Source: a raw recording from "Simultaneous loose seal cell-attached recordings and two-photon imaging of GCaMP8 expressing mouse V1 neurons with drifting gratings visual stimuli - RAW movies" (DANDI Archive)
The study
The authors express jGCaMP8 variants (s/m/f), jGCaMP7f or XCaMP-Gf in mouse primary visual cortex by AAV (synapsin promoter), and combine two-photon imaging with loose-seal, cell-attached recording of one neuron to test how fluorescence reports action potentials.

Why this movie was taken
It is one of many such recordings, not chosen for its content. The mouse (471994, male) was lightly anaesthetised; the sensor is jGCaMP8f (brighter when calcium rises), in layer 2/3 cell bodies and neuropil about 125 µm deep. Top panel: fluorescence, fixed contrast. Bottom: dF/F of the same field against each pixel's 25th percentile in the clip, black -34.2% to white +205.2%. The pipette-recorded putative pyramidal neuron is about 39% from the left and 50% from the top of each panel; its spikes are not shown in the frames. Pixels 0.39 µm. 201 frames cover 0-32.8 s, each averaging 20 raw frames taken at 122 Hz (about 0.16 s), so faster changes are blurred. Motion and bleaching are uncorrected, so movement can mimic dF/F changes. Gratings drifted (1 Hz) at 1.8-3.8 s (270°), 5.8-7.8 (135°), 9.8-11.8 (90°), 13.8-15.8 (135°), 17.8-19.8 (360°), 21.8-23.8 (180°), 25.8-27.8 (180°) and 29.8-31.8 (225°). The picture may be rotated or mirrored.

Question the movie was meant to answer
Does fluorescence in the recorded neuron and the surrounding field change over time, where, and how does any change relate to spikes and gratings?

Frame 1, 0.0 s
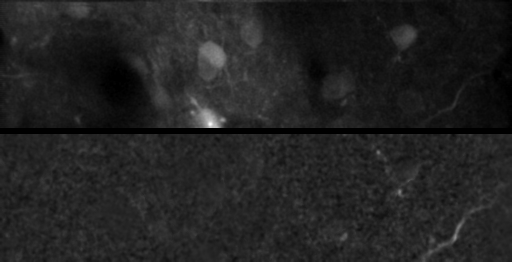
These are layer 2/3 neurons of mouse visual cortex, their somata set in a felt of dendrites and axons, with dark gaps that are probably blood vessels or their shadows. When a neuron spikes, voltage-gated channels admit calcium. jGCaMP8f binds it and brightens within milliseconds, then dims as pumps and buffers clear it. Synaptic input can also raise calcium locally in dendrites. The drifting gratings will test which cells are driven by which directions, while the pipette supplies the recorded cell's true spike times, which are not visible here. That cell lies in or beside the pair of touching, unequally bright somata left of centre. Resting brightness mixes sensor expression with calcium, so the intense cell at the field edge need not be active; it may be overexpressing.

The first grating is 1.8 s away, so any activity now is spontaneous. The somata, including the recorded pair, sit near baseline in dF/F, but a long thin neurite on the far right is elevated along its visible length, as are short stretches of process beside the nearby right-hand soma, which itself shows only a slight rise. Calcium is probably high in these processes after recent spikes or dendritic events, although a small shift in tissue position could mimic part of this.

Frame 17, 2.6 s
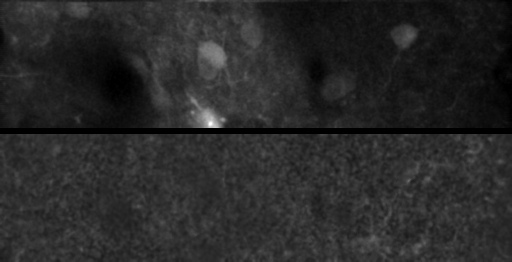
The tissue holds still, so a neurite that brightens and dims is probably admitting and clearing calcium rather than crossing the focal plane. The far-right neurite loses most of its rise by 0.7 s, returns at 1.6-1.8 s and is down again by 2.3 s. A process passing beside the right-hand soma tends to flicker with it while neighbouring somata keep their outlines, as expected of one neuron's branches sharing spikes or dendritic events. The right-hand soma acts separately: its whole body and descending process rise by about 20% at 0.7 s and fade over the next second, probably after spontaneous spikes.

By 2.6 s, 0.8 s into the 270° grating, neuropil is raised by roughly 10% across the field, perhaps from visually driven axons and dendrites or a brief network-wide depolarisation. The faint soma below the right-hand cell has not dimmed; brighter neuropil around it hides it. The touching pair shows no clear calcium rise. It may be poorly driven by this direction, but isolated spikes could still be missed because jGCaMP8f signals are brief and averaged here.

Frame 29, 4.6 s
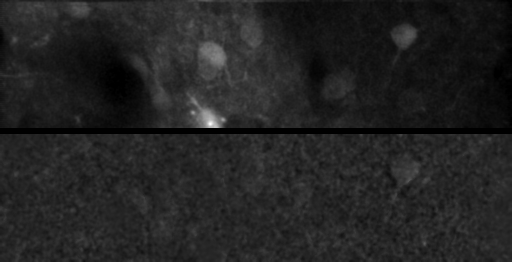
A neuron beside the dark, probable vessel now gives a clear calcium event. At 3.0 s, 1.2 s into the 270° grating, its elongated soma brightens together with a long process running up and away from it, and by 3.3 s most of that signal is gone. This is probably a short burst of spikes, with calcium entering the soma and dendrites together, because neighbouring somata hold steady. A branch passing just beside the touching pair lights up at the same moment, but its parent cell cannot be identified.

The right-hand soma rises across its whole body with its descending process at 3.6 s, subsides, then rises again from 4.4 to 4.6 s, after the grating has ended. Its outline does not move and the field stays in focus, so spiking is the likely cause. A small neuropil patch flickers at 4.3 s. The pipette logged one spike in the recorded cell at 2.7 s, yet neither partner of the pair rises clearly, so single spikes can pass unseen here. One trial cannot establish tuning.

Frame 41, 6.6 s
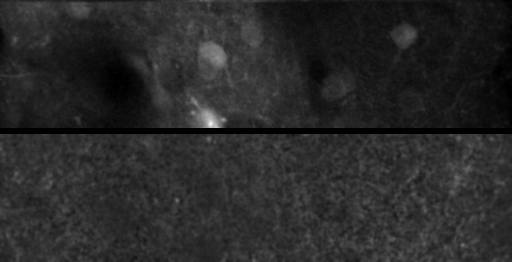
Two neurons fire spontaneously in the gap between gratings, each with a brief calcium transient. At 4.9 s a dim cell beside the right-hand dark gap lights up together with a short process leaving it. It is fainter at 5.2 s and nearly gone by 5.6 s, a fast rise and decay that suggests a short burst. The cell barely stands out at rest, probably because its sensor or baseline calcium is low. At 5.6 s a different soma near the upper left edge brightens and is nearly back to baseline by 5.9 s. Both precede the 135° grating, so neither is a response to it.

The right-hand soma's whole-body rise fades through 5.2 s, leaving a signal along its edge that probably belongs to the neurite passing beside it. This fits clearance of calcium after the 4.6 s event.

By 6.2-6.6 s, 0.4-0.8 s into the 135° grating, neuropil rises across the field, by about 15% on the right and 8% nearer the pair, with a stronger patch at far right. Visually driven axons and dendrites are a likely source, though spontaneous network activity could do the same. The touching pair shows no clear rise.

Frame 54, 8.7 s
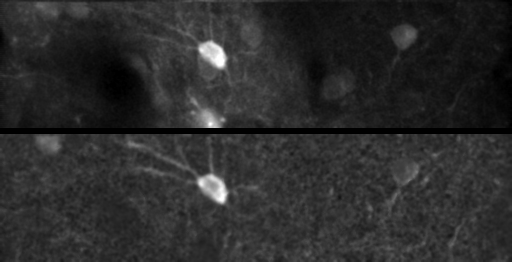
Both neurons of the touching pair fire, at different times, and the lower, dimmer one is almost certainly the recorded cell. At 8.0 s, when the pipette logged eight spikes, the lower soma rises by about 30% in a ring that lasts some 0.3 s and is largely gone by 8.4 s. The upper neuron has already risen by 13-24% at 7.5-7.7 s, in the last moments of the 135° grating and without recorded spikes. Its soma and several dendrites then climb from 8.4 s to far higher levels by 8.7 s, although the pipette logged only three spikes, at 8.7-8.9 s. Spikes probably back-propagate and open calcium channels along these branches. Its centre lags slightly behind its rim, as expected if calcium enters at the membrane and reaches the nucleus later.

The recorded burst follows the grating's end by 0.2 s, so it could be an offset response or spontaneous. An upper-left soma rises from 8.4 s, the right-hand soma with its process by 8.7 s, and neuropil with them, perhaps in a shared up-state. The far-right neurite brightens too, peaking near 8.0 s, probably with calcium because the field stays in focus.

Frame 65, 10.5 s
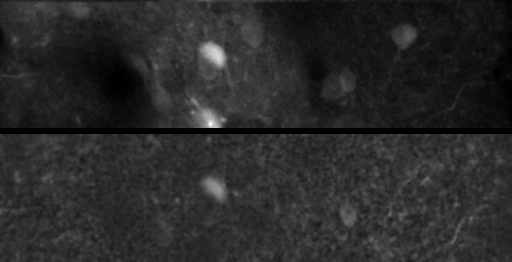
The upper neuron of the touching pair is finishing its burst, and its compartments clear calcium at different rates. Soma and dendrites peak around 9.0 s. The dendrites largely fade by 9.3 s, linger at 9.5 s, probably with further spikes, and are gone by 10.2 s. Thin branches have much membrane for their volume, so pumps and diffusion clear them quickly. The soma exceeds the display range until about 9.8 s, then falls. Its ring fills in by 9.0 s, and the centre then outlasts the rim, standing about twice as far above rest at 10.0 s and nearly three times by 10.5 s. The remaining central oval is probably calcium that entered the nucleus late and leaves slowly, so the sensor seems to be in the nucleus too.

The upper-left soma rises again at 9.5 s, supporting shared network drive before the 90° grating. At 9.8-10.0 s the elongated cell beside the left vessel fires again, together with the branch near the pair, as at 3.0 s; the pair of events suggests that branch is part of the same cell or shares its input. A soma beside the right-hand dark gap begins to brighten by 9.7 s, just before grating onset, and stays raised. The recorded lower neuron shows no clear rise, though the pipette logged two spikes at 9.9 s.

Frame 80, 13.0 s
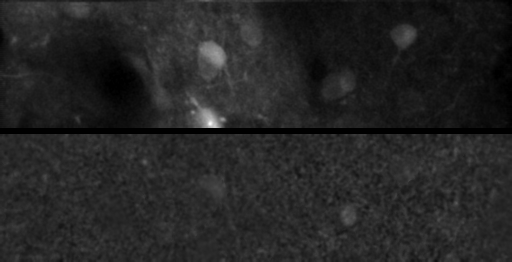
The upper neuron of the touching pair spends the 90° grating clearing calcium, then fires again after it ends. The central oval fades gradually to a small remnant at 12.1 s, which fits slow exit from the nucleus after the large burst. At 12.5 s a smaller rise fills the soma more broadly and reaches a thin descending dendrite, probably because a few new spikes back-propagated. It is already faint by 13.0 s, as expected of a smaller calcium load. A neuron at the upper margin of the left vessel flashes in the same 0.16 s, so the two may share input. An offset response to the 90° grating is possible, but the upper neuron's earlier rise began before the 135° grating had ended, which weakens that idea.

The soma beside the right-hand dark gap falls by about half by 11.2 s without reaching baseline, then climbs again from 11.5 s to a higher peak at 12.3 s, so it probably fires in repeated bouts. The upper-left soma flashes at 11.6 s, during the grating. The right-hand soma and its process brighten near 12.1 s, probably with spikes, because the field is still. The recorded lower partner shows no clear rise, and the pipette logged no spikes in this interval.

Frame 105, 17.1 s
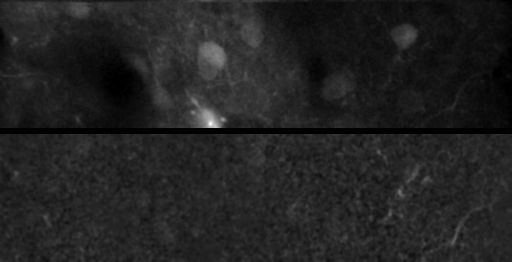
The network is mostly quiet through the second 135° grating, and the clearest event is in one upper-left soma. It jumps by more than 50% at 14.8-14.9 s, 1.0 s into the grating, is fading by 15.1 s and is nearly back by 15.7 s, probably a short burst. It gave no such rise during the first 135° grating, so a direction-specific response is not shown. Neuropil also stays low, unlike during the first presentation, so the cortical state probably differs between the two.

The upper neuron of the touching pair finishes clearing calcium by about 14.3 s and shows no new rise late in the grating or at 16.4-17.1 s after it. A burst like its first would be visible, so that burst was probably spontaneous, although a few isolated spikes could be missed. The recorded lower partner shows the difficulty: the pipette logged single spikes at 13.7 and 17.0 s, yet its soma stays near baseline.

The soma beside the right-hand dark gap has nearly cleared by 13.6 s. The far-right neurite brightens repeatedly, is weak at 16.4 s and returns by 16.7 s together with the process beside the right-hand soma. Because the field stays in focus, calcium events in one neuron's branches are the likelier cause.

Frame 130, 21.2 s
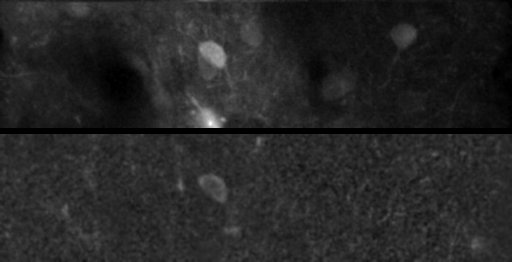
The upper neuron of the touching pair fires again, probably a short burst between gratings. It stays near baseline through the 360° grating and at 20.5 s, then rises by about 40% at 21.0 s, briefly lighting nearby dendrites, and is already weaker at 21.2 s. Its rim rises more than its centre, again suggesting that calcium enters at the membrane and loads the cytoplasm before the nucleus. A short segment below it, probably of its descending dendrite, is also raised. The rise comes 1.2 s after the grating ends and 0.8 s before the next, so it is probably spontaneous. The recorded lower partner fired two spikes at 21.0 s, so the pair may share input, but its own soma shows no clear rise then or with its single spike at 19.1 s.

Other neurons are active during the 360° grating. The upper-left soma flashes at 18.5 s, and the cell at the upper margin of the left vessel brightens from 18.7 s, peaks near 18.9 s and largely fades by 19.7 s. The faint soma below the right-hand soma rises as a ring at 19.8 s, fills in at 20.0 s and is gone by 20.5 s; its surroundings hold steady, so this is probably calcium. None of these is shown to be visually driven by one trial.

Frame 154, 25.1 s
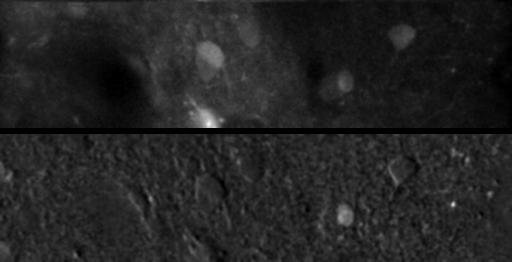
The upper neuron of the touching pair fires in two separate brief episodes, and a small cell beside the right-hand dark gap then becomes active. The upper soma's rise has cleared by 21.8 s, as expected of a modest spike load. It rises again, more weakly, at 22.5 s, 0.7 s into the 180° grating, and is back near baseline by 23.1 s while that grating continues. This could be a visual response or another spontaneous event. The recorded lower partner does not share it: the pipette logged no spike then. It fired two spikes at 23.2-23.3 s and one at 24.3 s without a clear rise.

The far-right neurite and the process beside the right-hand soma brighten together at 22.3 s, probably with calcium in one neuron's branches.

At 24.1 s, 0.3 s after the grating ends, a compact oval cell overlapping a dimmer soma begins to brighten, and it peaks at 24.8-24.9 s at nearly twice its resting level. Continued spiking is likely.

From about 24.5 s the tissue slides sideways, reaching about 0.8 µm by 25.1 s, so several somata and the left vessel margin show paired bright and dark edges. Those edges are movement, but they cannot explain the oval cell's body-wide rise, which began before them.

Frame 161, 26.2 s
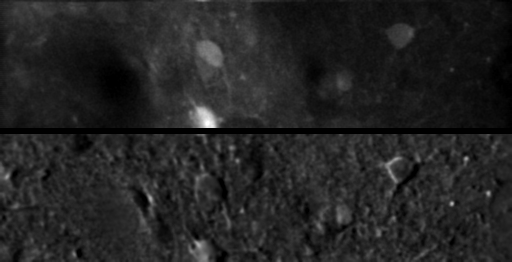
The small oval cell beside the right-hand dark gap is clearing its calcium, probably because its spiking has slowed or stopped. Its rise is already past its peak by 25.1 s, falls to about two thirds of that peak by 25.6 s, and still stands near half of it at 26.2 s. A single spike's jGCaMP8f signal should fade much faster, so later spikes or slow exit of calcium from the nucleus probably prolong the tail; the sensor itself can also dim more slowly after heavy activity (PMC12045362). The 180° grating, on since 25.8 s, has not visibly rekindled it.

The tissue remains displaced rather than springing back at once, which suggests a slower shift than heartbeat alone. The right-hand soma keeps a bright upper-left rim and dark opposite edge while its interior stays near baseline, so this is movement, not calcium. The same shift probably brings more of the intense edge cell into view, explaining its apparent rise.

The touching pair shows only edge effects, although the recorded lower neuron fired once at 26.2 s. At 0.4 s into the 180° repeat, it is too early to test the upper neuron's earlier response at 0.7 s.

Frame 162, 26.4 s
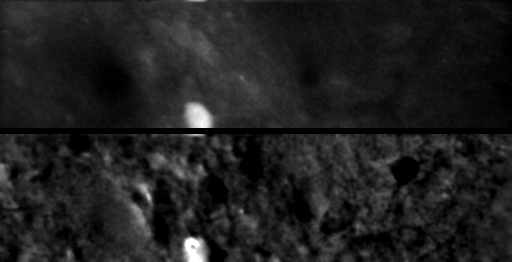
The brain has abruptly moved in depth, so the optical section now cuts a different layer of tissue. Between 26.2 and 26.4 s both neurons of the touching pair, the right-hand soma and the small oval cell all nearly vanish from fluorescence, leaving dark, soma-shaped gaps in dF/F where the pair and the right-hand soma sat. Falling calcium could not do this: it would not erase the resting signal of several neurons together within about 0.2 s. Silencing or inhibition is therefore not the explanation. A body movement or deep breath under light anaesthesia is likely, and the sideways shift of the last two seconds may have been its beginning.

The intense edge cell now shows a fuller, evenly bright soma without its ascending process, as expected if the section passes through a different part of it. Its large dF/F rise needs no spiking, though some cannot be excluded.

At 0.6 s into the 180° repeat, the recorded lower neuron and its upper partner are both out of focus, so the test of the upper neuron's earlier 0.7 s response is compromised.

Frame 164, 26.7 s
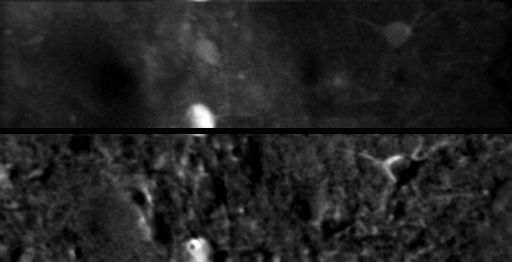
The brain is moving back toward its original depth, so neurons re-enter the optical section; they are not switching on. The right-hand soma returns first as a blur at 26.6 s and then, by 26.7 s, as a sharp cell with several dendrites. A soma that is probably the upper neuron of the touching pair also sharpens, and the intense edge cell regains a thin side process. Recovery within about 0.3 s fits a breath or brief twitch, and confirms that these cells had not lost calcium.

The return is incomplete. The right-hand soma's upper-left rim and dendrites look raised while its opposite side stays dark, as expected if the cell now sits slightly to one side of its usual place. A calcium rise should brighten the soma more evenly, though some dendritic calcium could be hidden here.

At 0.9 s into the 180° repeat, the upper neuron shows no clear rise, but a weak response like that at 22.5 s could have been missed while it was out of focus.

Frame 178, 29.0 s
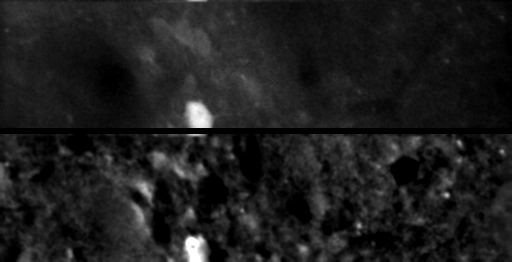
The brain is moving in depth repeatedly, so neurons slip out of the optical section again without any sign that they have stopped firing. The right-hand soma is sharp at 27.1 s, blurs at 27.6 s, partly returns by 27.9-28.2 s, is lost again at 28.4 s, returns dimmer by 28.7-28.9 s and vanishes at 29.0 s, leaving a soma-shaped gap in dF/F. The upper neuron of the touching pair also leaves a gap there, while a different, elongated profile appears beside it and the intense edge cell looks fuller, as at 26.4 s. Excursions come 0.7-1.2 s apart, which fits breathing better than the single twitch I allowed earlier, although nothing here records breaths. Each partial return is dimmer, so the resting depth has probably drifted too.

While visible through the rest of the 180° grating, the upper neuron shows no whole-soma rise, arguing against a strong sustained response. The recorded lower neuron fired single spikes at 26.9 and 27.4 s with no visible calcium rise, as for its other isolated spikes. An upper-left soma brightens at 27.1 s and fades by 27.6 s, possibly a real transient. Bright specks at far right from 28.2 s could be active neurites or merely newly focused ones.

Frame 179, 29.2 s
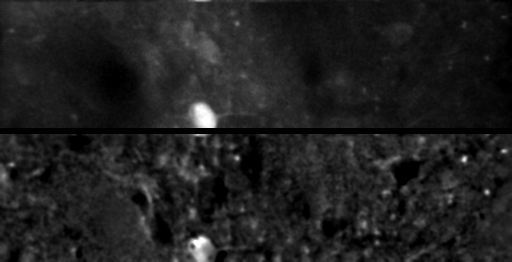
The brain is beginning to move back toward its usual depth, so neurons are re-entering the optical section rather than resuming firing. By 29.2 s the right-hand soma reappears as a faint blur, much as it did early in the 26.6 s recovery, and its gap in dF/F is still dark. The intense edge cell regains a thin, branching side process while its dF/F rise weakens. Calcium clearance alone could dim the soma but would not reveal a fine process, so its earlier rise was probably mostly focal.

The gap left by the upper neuron of the touching pair shrinks, and the elongated profile beside it gives way to a more compact oval. I cannot tell whether this is the upper neuron or a neighbour at another depth, and neither it nor the lower partner shows a clear calcium rise.

The far-right specks now sit in largely different places, which favours boutons or neurites passing through focus over local activity. No grating is on, and spiking cannot be judged here.

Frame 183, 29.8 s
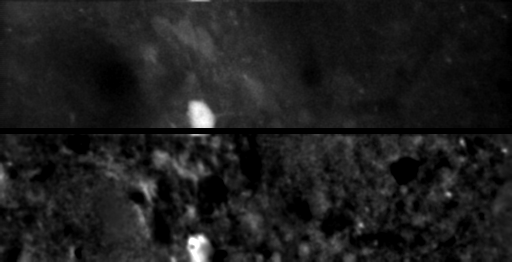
The brain returns only briefly toward its usual depth before moving away again, so neurons drop out of focus rather than fall silent. By 29.5 s the compact oval sharpens into a soma with a thin descending dendrite, which makes it most likely the upper neuron of the touching pair, settling my earlier doubt. Its interior stays near baseline and only its upper rim is raised, as displacement would produce, so there is no sign of a burst.

It dims slightly at 29.7 s, then it and the right-hand soma are lost by 29.8 s, while elongated profiles from another depth replace it and the edge cell looks fuller. Most of the far-right specks, steady from 29.4 to 29.7 s, vanish too, supporting focal change. This excursion follows the last by about 0.8 s, close to the spacing of the two before it, so a roughly rhythmic driver such as breathing remains plausible. The 225° grating is just starting, with the recorded lower neuron out of focus.

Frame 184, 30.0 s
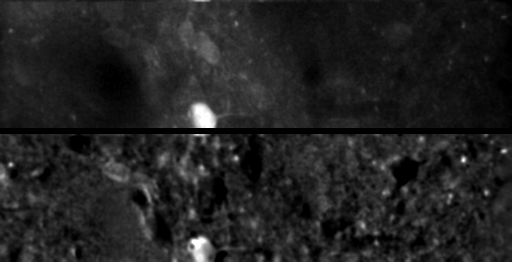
The brain is moving back toward its usual depth, so most neurons are re-entering the optical section rather than answering the 225° grating, which is only about 0.2 s old. By 30.0 s the elongated profiles beside the touching pair's usual position give way to a compact oval, probably the upper neuron again, and the gap it left in dF/F narrows to a strip along one side. The right-hand soma returns as a faint blur, still far below baseline, and the edge cell regains its thin, branching side process. The same sequence occurred at 29.2 s, which supports a repeated path through depth, whatever drives it.

A soma at the upper margin of the left vessel now appears with a raised rim and a dimmer centre, about 30% above rest. It showed no such rise at 29.2 s, at a similar depth, and it lies where a cell flashed at 12.5 and 18.9 s, so calcium entering its cytoplasm is more likely than refocusing alone. The compact oval shows no body-wide rise, so there is no sign of a burst, though weak spiking cannot be judged.

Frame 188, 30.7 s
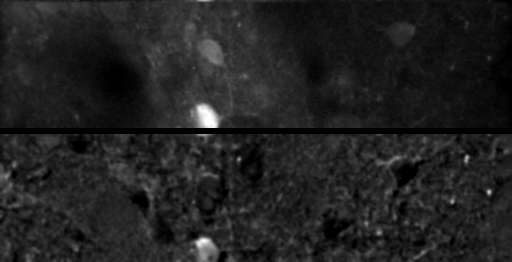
The brain is still drifting back toward its usual depth, more slowly than in the 26.6 s recovery, while two upper-left neurons probably fire briefly. The soma at the vessel margin climbs to about 60% above rest at 30.3 s and is down to 25% by 30.7 s. A soma near the upper-left edge brightens across its outline at 30.3 s, by about 40%, and has halved by 30.7 s. Both rise and fall while the focus improves steadily, and neither was raised at comparable depths in the preceding second, so calcium from shared input is the likelier cause. The timing, 0.5 s into the 225° grating, allows a visual response, but one trial cannot establish it.

The upper neuron of the touching pair sharpens progressively and by 30.7 s shows its thin descending dendrite. Its interior stays at or below baseline, with only a raised upper rim, so there is no sign of a burst 0.9 s into the grating. The pipette logged no spikes in the recorded lower partner. The right-hand soma also sharpens, but remains a dark gap in dF/F with a raised rim and side process, so it is not yet fully back in place.

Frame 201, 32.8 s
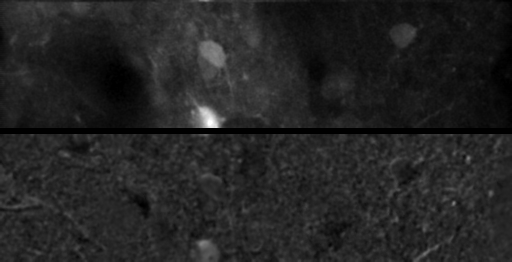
The brain settles almost back to its usual depth, so the last frames show neurons regaining focus rather than a wave of firing. The return is not smooth. By 31.8 s the intense edge cell begins to regain its ascending process, at 32.3-32.5 s it looks fuller and the right-hand soma's dF/F gap deepens again, and by 32.8 s the process is clear, the gap has shrunk and the touching pair's lower partner is distinct again.

The lower branches of the far-right neurite are strongest at 31.8-32.3 s and weaker at 32.8 s, while its middle stretch stays at baseline. In earlier events these parts brightened together, so a fibre crossing the focal plane fits better here, although some calcium entry cannot be excluded. A long fibre at far left becomes clearer by the end, probably also by refocusing.

The upper neuron's slight final rise, mostly at its rim, is too small and too tied to refocusing to call spiking, and its first second of the 225° grating was poorly sampled. The recorded lower neuron needs no such caution: the pipette logged no spikes in it during or after this grating.

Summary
Layer 2/3 neurons admit calcium when they spike. jGCaMP8f reports the rise, and pumps, buffers and diffusion then clear it. For about 24 s the tissue held still and the field showed sparse, mostly brief activity. An elongated cell flashed with its process at 3.0 s and again at 9.8 s; an upper-left soma flashed repeatedly, including at 5.6, 8.4-9.5, 11.6 and 14.8 s. The lower neuron of the touching pair rose at 8.0-8.2 s. Its upper partner rose slightly at 7.5-7.7 s, then strongly from 8.4 s with its dendrites, peaking near 9.0 s. The dendrites cleared by 10.2 s, while a central somatic signal lasted past 12 s. Weaker rises followed at 12.5, 21.0 and 22.5 s. A small oval cell beside the right-hand dark gap was raised from 9.7 s past 13 s, with a peak at 12.3 s, and again from 24.1 s. A far-right neurite flickered repeatedly, probably with calcium. From 24.5 s the tissue slid sideways, and from 26.4 s repeated movements in depth removed and restored whole neurons. By 32.8 s focus had largely recovered.

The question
Yes, in part. Fluorescence changes in single somata and their processes, clearly until about 25 s; afterwards most changes are movement, though two upper-left cells probably fired near 30.3 s. The recorded cell is almost certainly the lower partner: its only clear rise, about 30%, coincides with the eight spikes logged at 8.0 s. Its isolated spikes and pairs gave no rise clearly above the noise, so a flat trace does not mean silence. The brighter upper neuron is not the recorded one: its 12.5 and 22.5 s rises had no recorded spikes, and its largest rise coincided with only three. The recorded burst came 0.2 s after the first 135° grating and did not recur after the second, so no grating response is established. Neuropil rose during several gratings but not the second 135°.

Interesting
First, the upper neuron's centre lagged its rim early (7.7-8.4 s), then stood nearly three times as far above rest by 10.5 s. Calcium probably reaches the nucleus late and leaves slowly. I am moderately confident. Delayed nuclear rises occur in cultured neurons (PMC9795003), but another study found no delay across the nuclear envelope (PMC1950097), and jGCaMP8f itself slows after heavy activity (PMC12045362). A nuclear marker with faster imaging, and a nuclear-excluded sensor that should lose the tail, would test this.

Second, the recorded neuron's spikes (8.0 and 8.7-8.9 s), the upper neuron, an upper-left soma, the right-hand soma and neuropil all rose within about a second. Shared drive, perhaps an up-state, is possible. My confidence is low to moderate, because this is one event. Longer recordings with local field potential could test for repeated coactivity.

Third, the intense edge cell looks evenly filled when its soma is in section (26.4 s onward), suggesting abundant sensor in the nucleus. In cultured neurons, nuclear GCaMP accumulation tracks expression level and goes with shorter neurites (PMC5904127). My confidence is low to moderate; a z-stack, nuclear stain and patching that cell would help.

